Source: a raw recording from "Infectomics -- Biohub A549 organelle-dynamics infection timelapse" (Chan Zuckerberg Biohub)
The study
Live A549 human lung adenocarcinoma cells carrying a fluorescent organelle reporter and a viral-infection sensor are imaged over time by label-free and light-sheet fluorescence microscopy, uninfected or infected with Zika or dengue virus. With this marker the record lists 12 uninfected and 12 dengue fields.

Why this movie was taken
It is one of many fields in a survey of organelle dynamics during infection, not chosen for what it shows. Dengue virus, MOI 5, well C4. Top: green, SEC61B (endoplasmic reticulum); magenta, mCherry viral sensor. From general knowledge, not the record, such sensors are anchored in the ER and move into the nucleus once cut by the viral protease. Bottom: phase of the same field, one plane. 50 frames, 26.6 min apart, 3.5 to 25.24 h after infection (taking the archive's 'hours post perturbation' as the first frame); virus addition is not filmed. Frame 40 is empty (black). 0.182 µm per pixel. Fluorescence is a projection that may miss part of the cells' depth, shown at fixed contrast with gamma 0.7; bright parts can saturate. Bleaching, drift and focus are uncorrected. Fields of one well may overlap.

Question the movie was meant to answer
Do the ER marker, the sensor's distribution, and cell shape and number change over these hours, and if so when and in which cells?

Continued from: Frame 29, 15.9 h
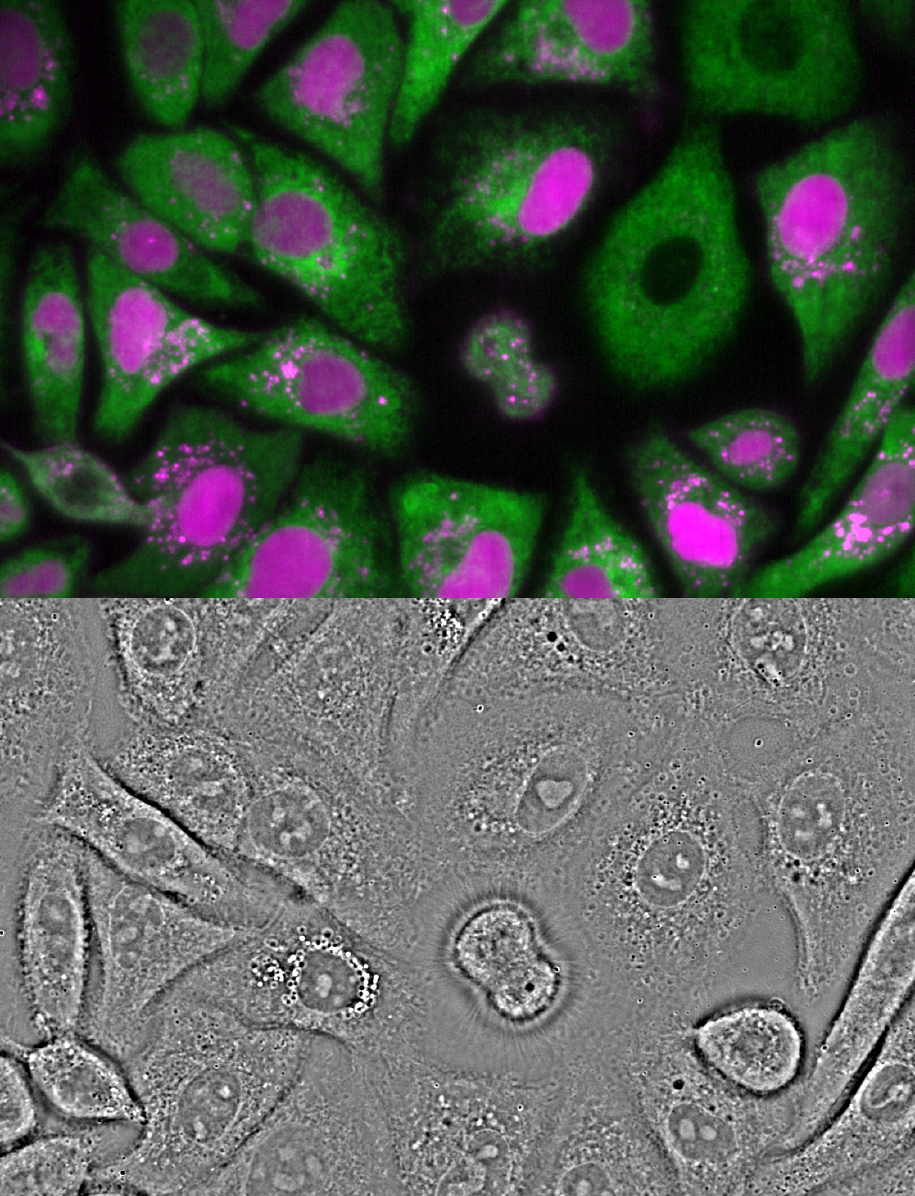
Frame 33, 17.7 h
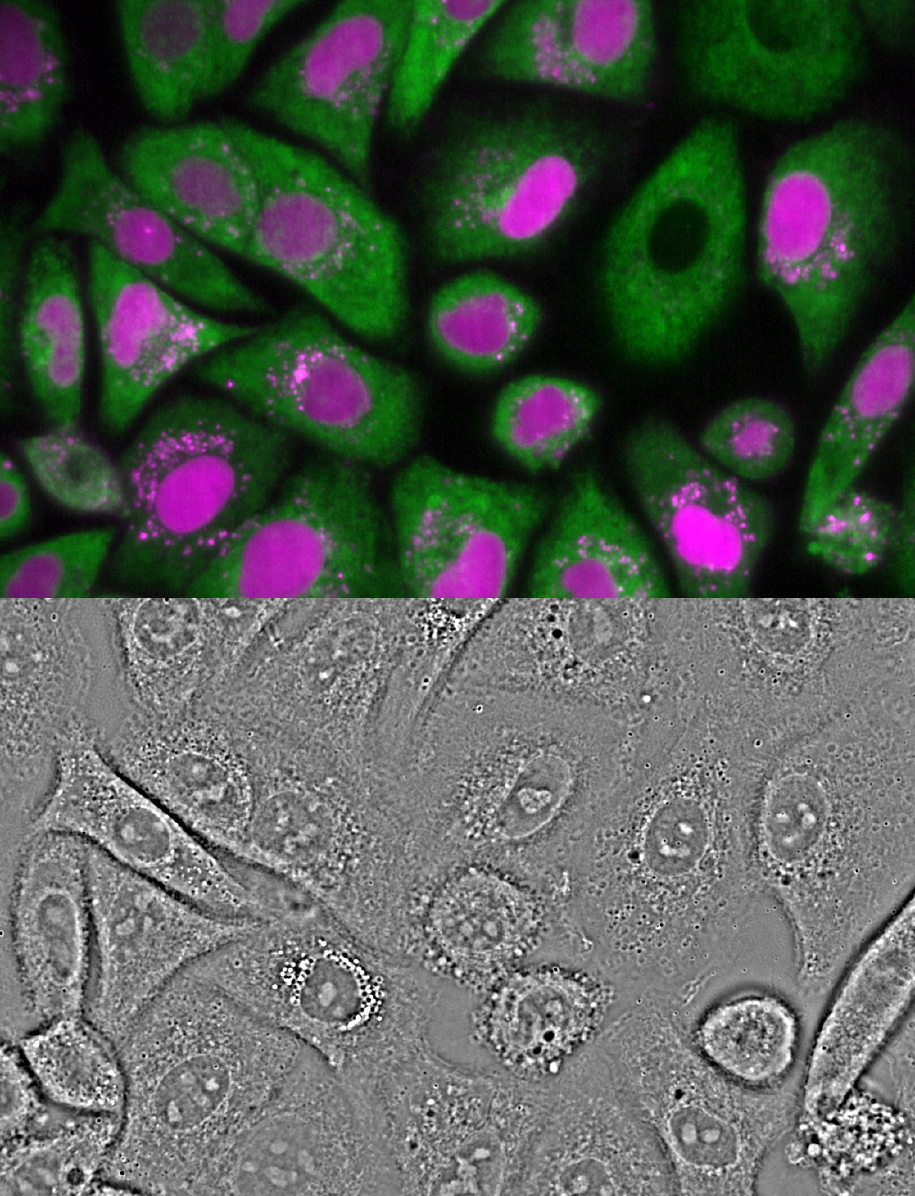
The central cell has finished dividing, while a cell at the lower right edge is now probably dying. By 16.4 h cytokinesis has given the central cell two daughters, and their nuclei concentrate mCherry over about the next hour. This again fits import of an existing soluble pool once the envelope re-forms, so it is weak evidence for new protease cutting. The daughters spread slowly, with granular or blebbed margins.

The edge cell, rich in large puncta but only modest in nuclear mCherry, collapses within one interval: still attached, with a sharply bounded nucleus at 15.9 h, it is rounded and covered in blebs by 16.4 h. It stays shrunken, without chromosome plate or daughters, which favours apoptosis over mitosis. Neighbours with far brighter nuclei remain flat, so nuclear mCherry does not predict this death.

The wedge-shaped cell rounds further, with a rim of small blebs at 16.4 h that is smooth again by 17.7 h. Its nuclear signal dims, perhaps through leaving the imaged depth. The one-sided ER in the cell above centre softens at 17.7 h, weakening the case for stable local remodelling.

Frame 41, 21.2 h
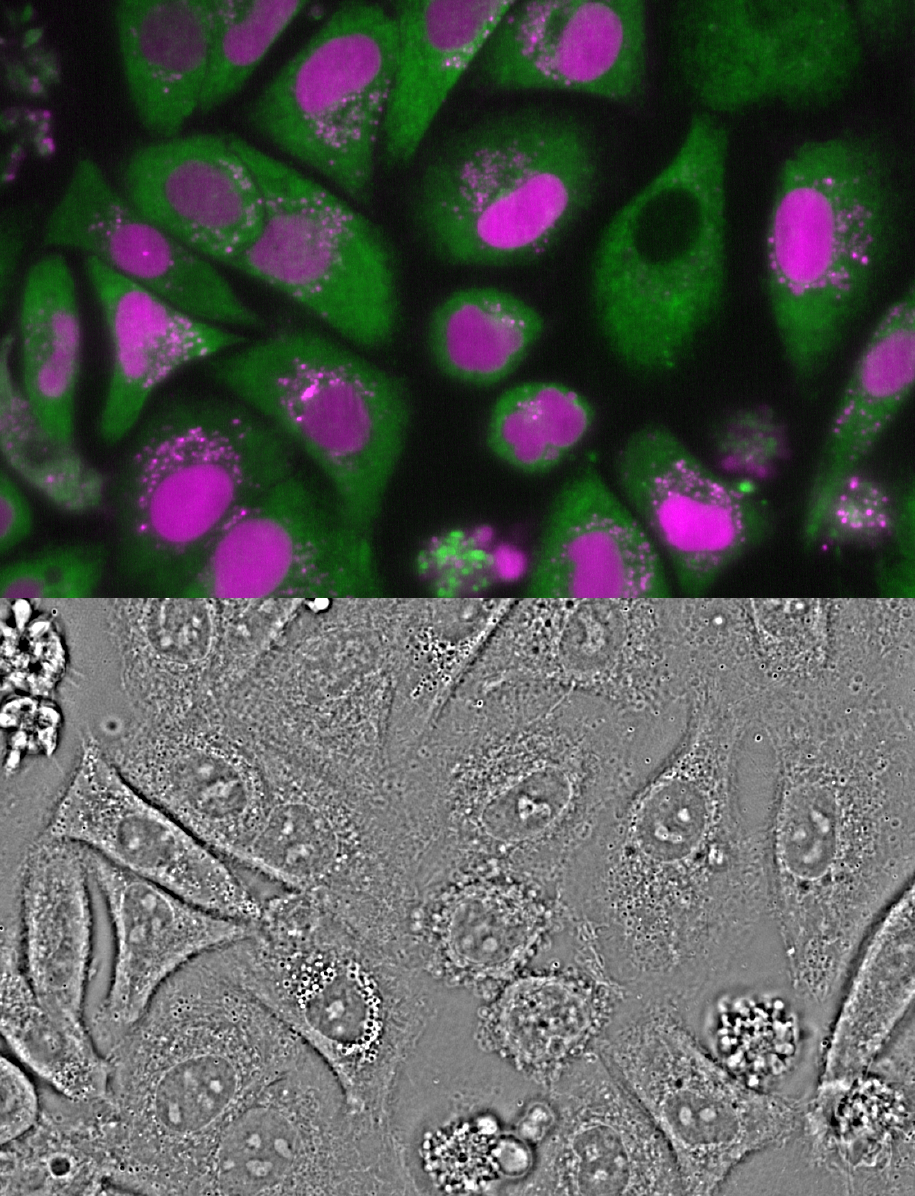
Cell death is now spreading through the sheet. The wedge-shaped cell, rounded for hours, shows a rim of blebs again at 19.0 h, smooths by 19.9 h with a compact mCherry-filled nucleus, and by 21.2 h is a cluster of blebs without a distinct nucleus. The lower middle cell, whose nucleus was indented by its ER and puncta patch, is still flat at 19.9 h but blebbed by 20.3 h, and then breaks up with SEC61B in bright clumps beside an mCherry-filled bleb. At the upper left edge, a flat cell with nuclear mCherry leaves its place by 19.9 h; a blebbed body appears there at 20.3 h and two at 21.2 h. This looks like apoptosis. Three uninfected fields show divisions but no such blebbed corpses, and a second dengue field of this well shows many, so infection probably drives it.

SEC61B has also dimmed by about a fifth in the cytoplasm since 15.9 h, while uninfected fields barely change; infected cells may be making less of it or losing ER. The wedge-shaped cell's earlier rounding, which I read as motility, may have been a slow decline. Still, many cells with brighter nuclei stay flat with SEC61B spread through the cytoplasm, so nuclear mCherry does not by itself predict death. The central cell's daughters remain compact and blebbed, one with a deeply lobed nucleus, suggesting impaired re-spreading after mitosis.

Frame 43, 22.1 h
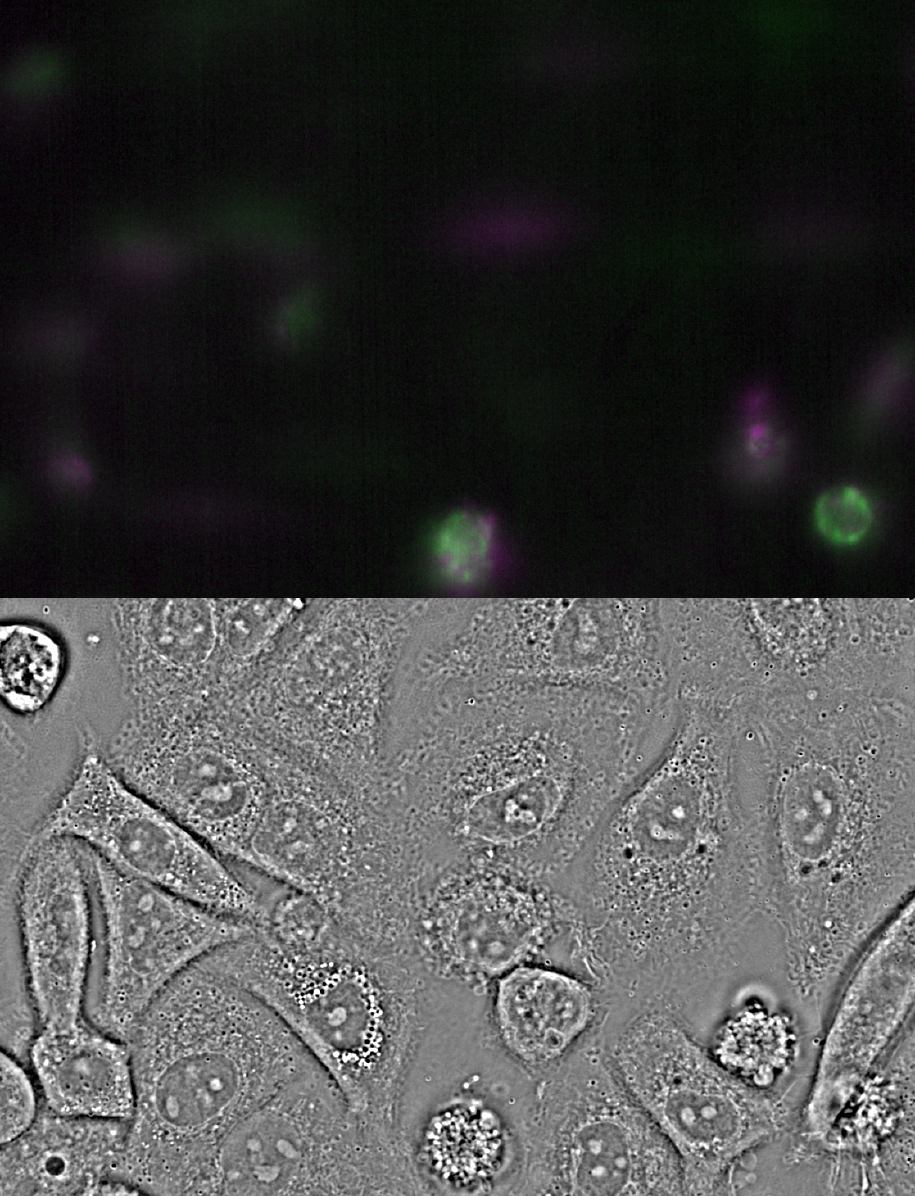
Most of the sheet is still alive and attached. At 22.1 h phase shows flat cells with intact nuclei and nucleoli, so the near-total loss of SEC61B and mCherry there is a fluorescence focus failure, which leaves mainly tall, rounded bodies visible. The last usable fluorescence, at 21.7 h, shows SEC61B still spread through the cytoplasm, mCherry-filled nuclei little changed and the SEC61B-rich cell's nucleus still dark.

Cell loss continues. The elongated granular cell at the top edge leaves its place by 21.7 h, by either detaching or retracting out of view. The lower middle corpse has lost its large blebs by 22.1 h, and one smooth rounded body replaces the two blebbed ones at the upper left edge, perhaps a swollen corpse or a drifting cell.

The central cell's lower daughter exchanges its blebbed margin for a smooth, angular one by 22.1 h, so my suggestion of impaired re-spreading may reflect delay instead. The mCherry-poor lower-left cell shortens into a compact polygon without fragmenting, a contraction that need not be death.

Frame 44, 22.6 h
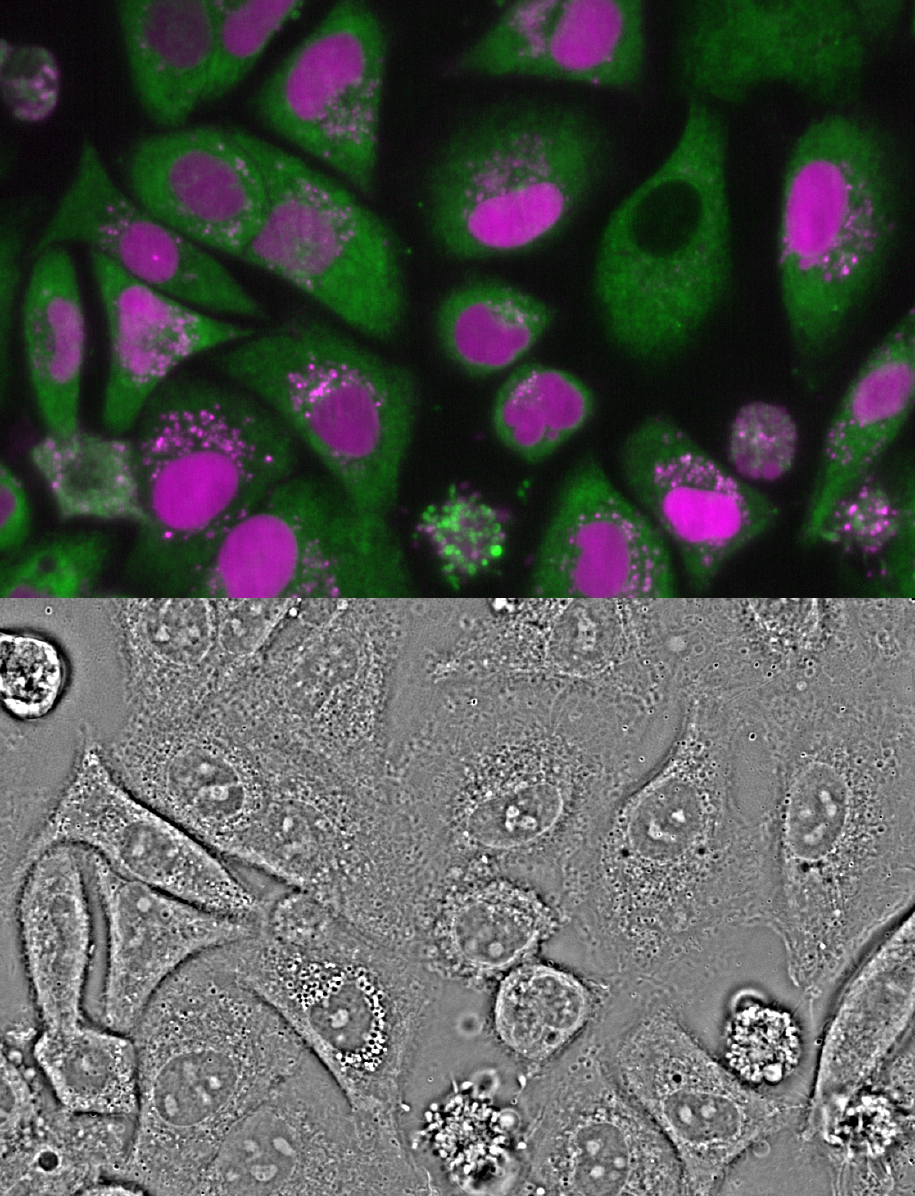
The returning fluorescence confirms that most cells kept an intact ER and nuclear barrier through the focus failure: SEC61B still fills their cytoplasm, mCherry stays confined to sharply bounded nuclei, and the SEC61B-rich cell remains dark inside its nucleus.

The lower middle corpse is breaking up. Its SEC61B is now in many small, bright vesicles, some scattered around it, and its large mCherry-filled bleb is gone. Soluble mCherry probably leaked out or left with the shed bleb, while membrane-anchored SEC61B stayed in ER fragments. The rounded body at the upper left edge has patchy mCherry, little SEC61B and no distinct nucleus, favouring a corpse over a drifting live cell.

The contracted lower-left cell is hazy in fluorescence, as a tall cell would be, but keeps a mCherry-poor nucleus that SEC61B surrounds and phase outlines with a nucleolus. It is therefore probably alive; because it has little nuclear mCherry, it may be infected late, resist the virus or escape the sensor. The central cell's daughters keep indented or lobed nuclei, with puncta beside the indentations; the upper one remains blebbed.

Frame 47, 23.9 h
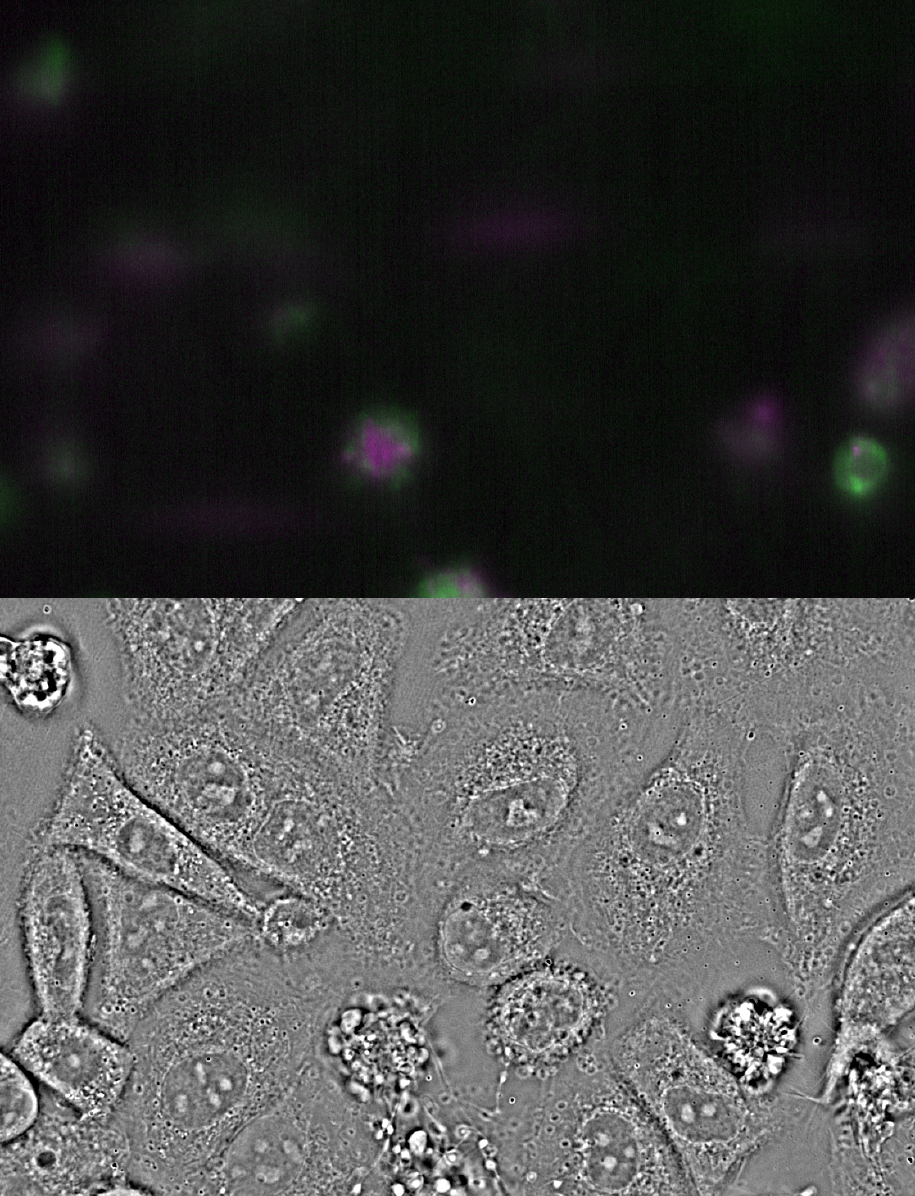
Another cell is now dying, abruptly. The flat cell with the perinuclear ring of refractile granules keeps its spread SEC61B, sharply bounded mCherry-filled nucleus and puncta through 23.5 h. By 23.9 h phase shows a rounded, blebbed body with thin retraction fibres in its place. This loss of adhesion plus blebbing favours apoptosis over mitosis, and dengue probably contributes, since uninfected fields show no such collapse. Nuclear mCherry gave no warning: it was moderate and steady, while brighter neighbours survive.

The lower middle corpse disperses from 22.6 h, its SEC61B vesicles, some ring-like, separating from mCherry puncta, as expected if ER fragments and lysosomes or aggregates come apart separately. Some lodge against the granular cell before it collapses, but that does not show they killed it.

In the central daughters, blebbing is reversible: the upper smooths and begins to flatten while the lower becomes rough again, so blebbing alone is not a sign of death. The contracted lower-left cell keeps its nucleus and nucleolus. Fluorescence focus fails again at 23.9 h, but phase shows most cells intact.

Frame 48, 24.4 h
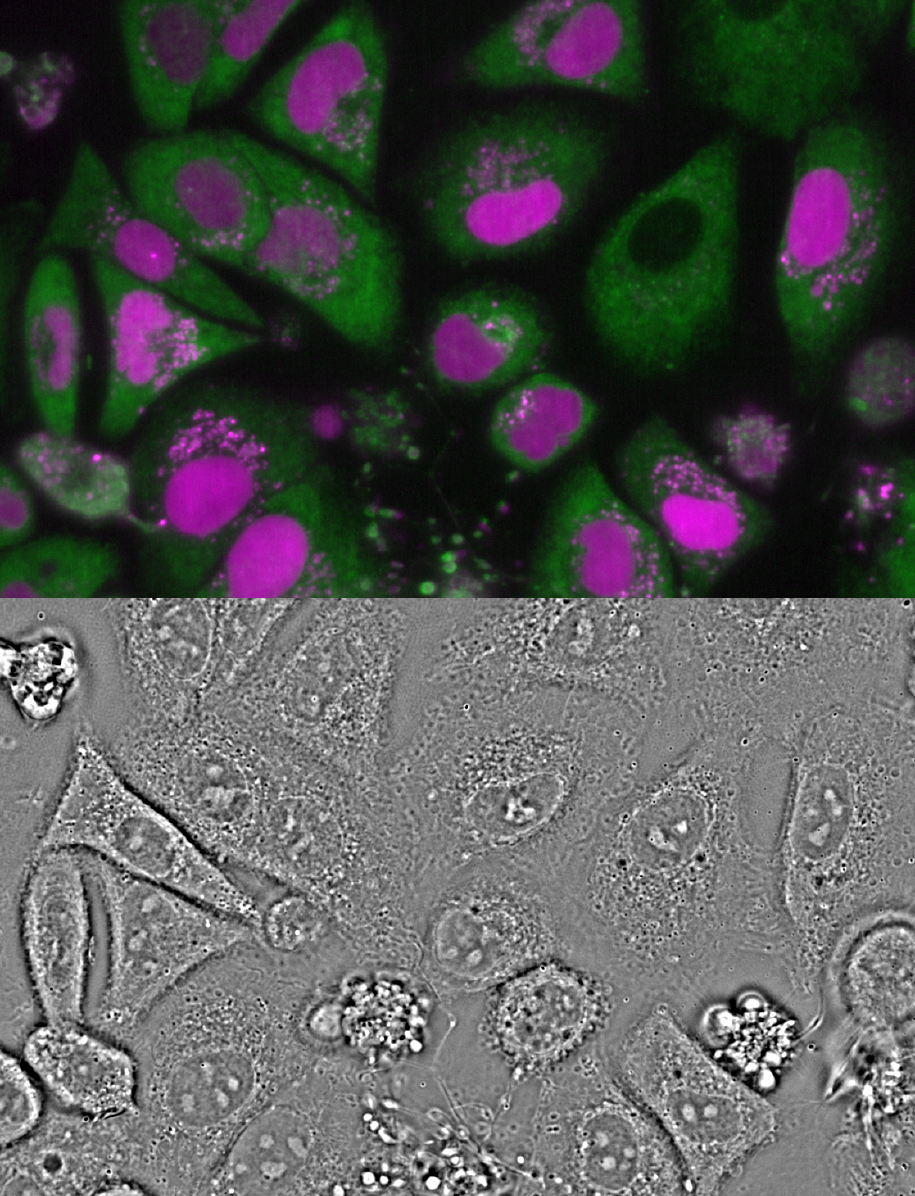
The granular cell that collapsed at 23.9 h is now losing its contents, which confirms death rather than mitosis. Phase shows a tight cluster of blebs with one smooth bleb pushed out beside it. That bleb holds mCherry but almost no SEC61B, while the cluster keeps only faint SEC61B vesicles. Soluble mCherry has probably flowed into the bleb or leaked out as the ER fragmented, much as in the lower middle corpse, though the changed focal depth may hide part of the body.

The contracted lower-left cell takes a smoother outline, trailing a thin tether. It still shows a nucleus with a nucleolus in phase and does not bleb, so it is probably alive. At the right edge, an attached cell rounds up within one interval, leaving fibres behind; its mixed mCherry fits either envelope breakdown at mitotic entry or early death.

With focus restored, the surviving cells keep spread SEC61B and bounded nuclear mCherry, and the SEC61B-rich cell's nucleus stays dark. Their cytoplasmic SEC61B is now well over a third below its 15.9 h level, a loss uninfected cells do not share.

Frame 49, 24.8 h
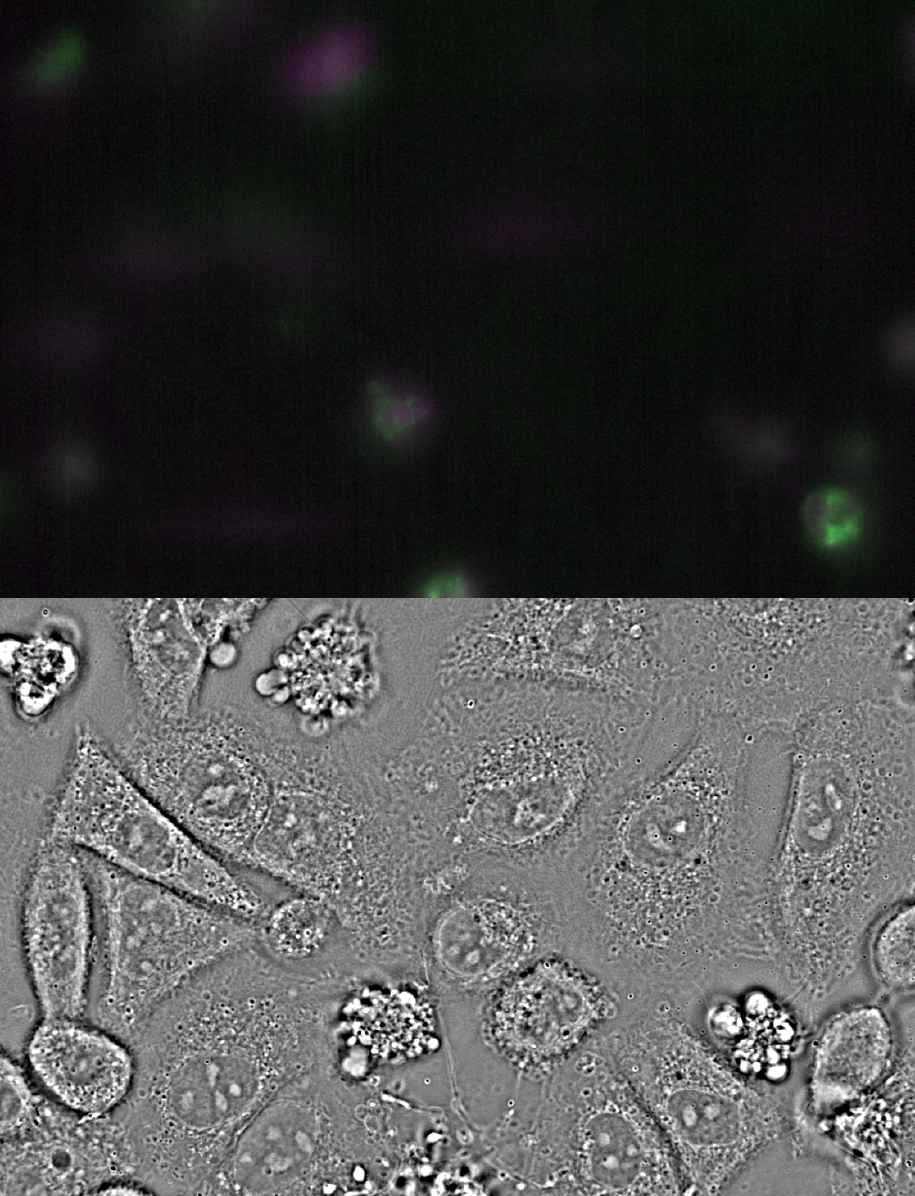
Apoptosis-like death claims another cell within one 27-min interval. The triangular flat cell near the top, which at 24.4 h still had spread SEC61B, a sharply bounded mCherry-rich nucleus and puncta beside it, is a rounded cluster of blebs in phase by 24.8 h. Its collapse resembles that of the granular cell, and infection probably contributes. The neighbour at the top edge pulls in its margin and carries a round bleb, perhaps the start of the same process. A bright, well-bounded nucleus thus neither guarantees survival nor gives a timed warning, since equally bright neighbours remain flat.

At the right edge, two smooth rounded bodies now touch where one rounded cell stood. This favours division over early death, although the lower body could be a neighbour rounding up, and the field edge hides part of the other.

The contracted lower-left cell stays smooth and unfragmented around a visible nucleus, as a live cell would. The granular cell's corpse keeps a smooth bleb, now smaller and tucked closer against it.

Fluorescence is out of focus again, so ER and sensor changes cannot be judged; phase shows most cells attached with nucleoli.

